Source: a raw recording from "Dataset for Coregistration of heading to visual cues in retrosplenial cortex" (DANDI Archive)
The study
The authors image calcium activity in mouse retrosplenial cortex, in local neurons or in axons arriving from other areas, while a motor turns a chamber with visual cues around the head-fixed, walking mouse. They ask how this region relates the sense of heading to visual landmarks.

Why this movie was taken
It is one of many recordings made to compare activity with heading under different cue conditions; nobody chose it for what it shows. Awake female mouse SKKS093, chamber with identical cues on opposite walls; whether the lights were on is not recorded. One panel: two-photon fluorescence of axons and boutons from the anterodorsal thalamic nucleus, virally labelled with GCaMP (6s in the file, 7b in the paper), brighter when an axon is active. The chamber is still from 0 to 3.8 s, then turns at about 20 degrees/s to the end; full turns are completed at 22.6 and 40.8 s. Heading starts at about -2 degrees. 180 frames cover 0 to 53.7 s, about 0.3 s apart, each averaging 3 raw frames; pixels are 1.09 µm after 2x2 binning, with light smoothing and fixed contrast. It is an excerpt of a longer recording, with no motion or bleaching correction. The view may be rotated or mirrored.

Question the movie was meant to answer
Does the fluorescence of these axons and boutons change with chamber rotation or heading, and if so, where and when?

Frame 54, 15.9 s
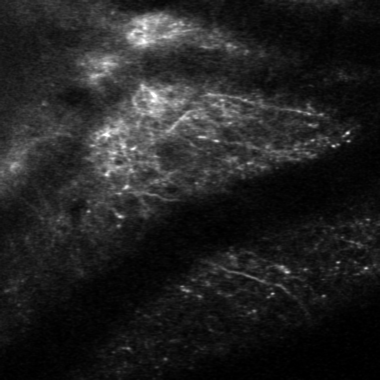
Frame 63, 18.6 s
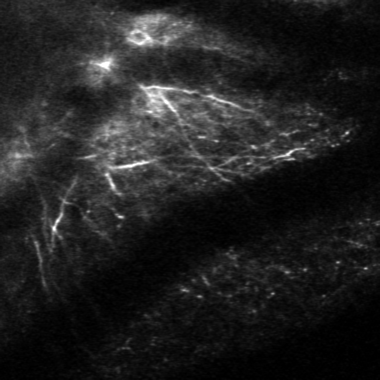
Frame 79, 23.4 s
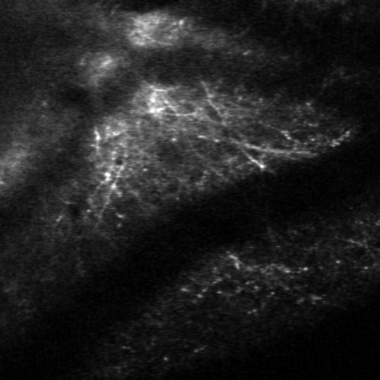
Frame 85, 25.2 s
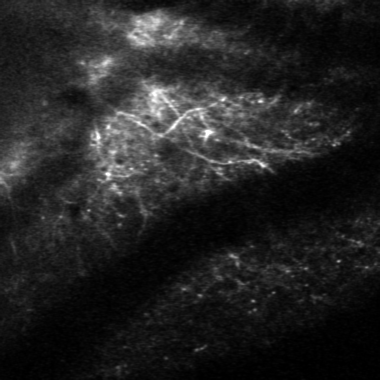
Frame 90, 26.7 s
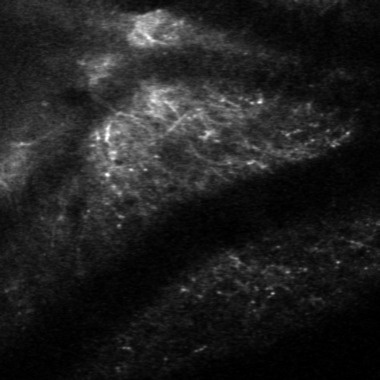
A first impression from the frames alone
One axon stretch fires at two very different headings with different arms lit each time. Frames: the central bend is bright near 13.8 s (about 195 degrees) with an arm running toward the mesh tip along the upper side, and again near 25.2 s (about 45 degrees) with a new arm toward the outer mesh. In the second event the visible stretches rise within about 0.2 s. Inference: either two axons with different tuning run together through the bend, or one axon's branches are recruited selectively, for example by branch-point conduction failure or local presynaptic control. Branch-selective signalling in a head-direction axon would be notable; bundled axons are the simpler reading.

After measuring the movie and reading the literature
One thalamic axon stretch, two differing events
A bent stretch of thalamic axon lights up twice at different headings with different fibres lit around it each time, most likely because more than one axon overlaps there in the flat image, although the movie cannot show which fibres are joined.

Axons from the anterodorsal thalamus carry a heading signal into retrosplenial cortex. In this clip one bent stretch of axon lights up twice, near 14 s (195 degrees) and near 25 s (45 degrees), with different fibres lit around it. The count is one stretch, two events, one mouse.

What is seen is solid. The bend rises to 281 and 196 units against a spread of 18, and all six measured arms switch between events. The ridge lies in the same place to within 0.2 um (median), so lateral motion does not explain it.

What joins to what is untested. A z-stack or sparse labelling would decide, and neither exists here. I favour overlap of more than one axon in projection (about 0.85). In the likelier form one axon fires in both events and the arms belong to neighbours. Seven of nine remote regions that follow the bend fire in both events, the spot fires alone at frame 70, and in another mouse one forked axon lit both arms in four of four events.

Several measurements go against that form. Brightness along the bend correlates only 0.45-0.55 between events, against 0.89-0.92 within them, as expected if two fibres, or extra crossing fibres, contribute. Two of nine remote regions fire only once, and a stricter test finds 3 of 27. Other structures also repeat at both events, so the remote regions may be co-tuned axons and not branches. Only one of six arms fires alone convincingly. The early fade of the upper-right arm overlaps sites assigned to the same axon. The bundle reading is therefore kept at about 0.35.

Selective recruitment of a branch remains possible for the left arm of the second event, which runs into the bend and rises with it. Uniform boutons in another thalamic projection and reliable conduction in culture make it unlikely, but neither study used these axons.

Projection, averaging and excerpting matter. A single plane, 2x2 binning to 1.09 um and smoothing can merge fibres into one line. Averaging three frames hides order of onset below 0.3 s. The excerpt holds under three turns, so one event per heading cannot show tuning, and the bend was silent in four of four checks in other laps. A small axial shift is not excluded. Drift of thalamic heading cells is known elsewhere but was not decoded here.

The source paper reports unimodal average tuning and keeps one of any correlated regions, so it does not address this in the parts read. The practical lesson is narrow: in this mesh, a continuous bright line need not be one axon.

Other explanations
1. Two differently active fibres bundled through the bend (first reader's simpler reading), about 0.35. For: profile r between events 0.45-0.55 against 0.89-0.92 within; local ridge scatter larger between events; arms differ at both ends. Against: median ridge offset 0.2 um or less along about 60 px; 7 of 9 remote sites share both events. Extra fibres crossing the bend in one event would also change the profile.

2. One axon with branches recruited selectively, about 0.07. For: the B left arm is continuous with the bend, silent in A, never clearly alone. Against: the spot fires without the bend; 4 of 4 events in the 1 forked control axon lit both arms; no branch-point failure in over 8 million spikes in cultured cortical axons, a different preparation.

3. Axial shift revealing different arms, about 0.05. Static texture correlation A-B is 0.59 (mesh) and 0.70 (lower bank), against 0.65 and 0.75 for quiet frames: slightly lower, so not excluded. Arms switching both ways while the bend stays bright argues against it.

4. Lateral motion, saturation or duplicated frames, about 0.01.

5. Heading part: true two-peak tuning to paired cues. Separation is 210-216 deg (150 deg the other way), not 180, and 0 of 4 checks in other laps were positive.

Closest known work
Nearest: PMC12488484, opened in part: boutons on one corticostriatal axon can show unique calcium transients; parafascicular thalamostriatal axons showed no such heterogeneity. Same: same-axon calcium differences in vivo. Differs: single boutons with visible axons, striatum; here whole arms, ADN axons, not traced. Left as new: only the unproven chance of branch differences in an ADN axon.

PMC5633342, opened in part: no conduction failures in over 8 million spikes; culture, electrical.

PMC9770022, opened in part: rat ADN heading cells under head-fixed rotation; preferred directions drift more readily in dark.

PMC10060160, opened in part: mouse ADN population calcium imaging; drift and reset with cues; freely moving.

PMC10082791, source paper, opened in part: unimodal average ADN tuning.

PMC10932540: abstract only, not opened.

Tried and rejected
Dropped from the first version: 'nine remote sites repeat both events' (7 of 9 do), 'arms fire alone' as a general claim (1 of 6 convincing), and the fade of the upper-right arm as evidence of a separate fibre. NMF split events by time, not by fibre. Ridge width cannot resolve two fibres closer than about 3 px. Population lags do not establish a heading slip. A check failed part-way and was redone in a check. Control traces were misplaced in a check and corrected in a check.

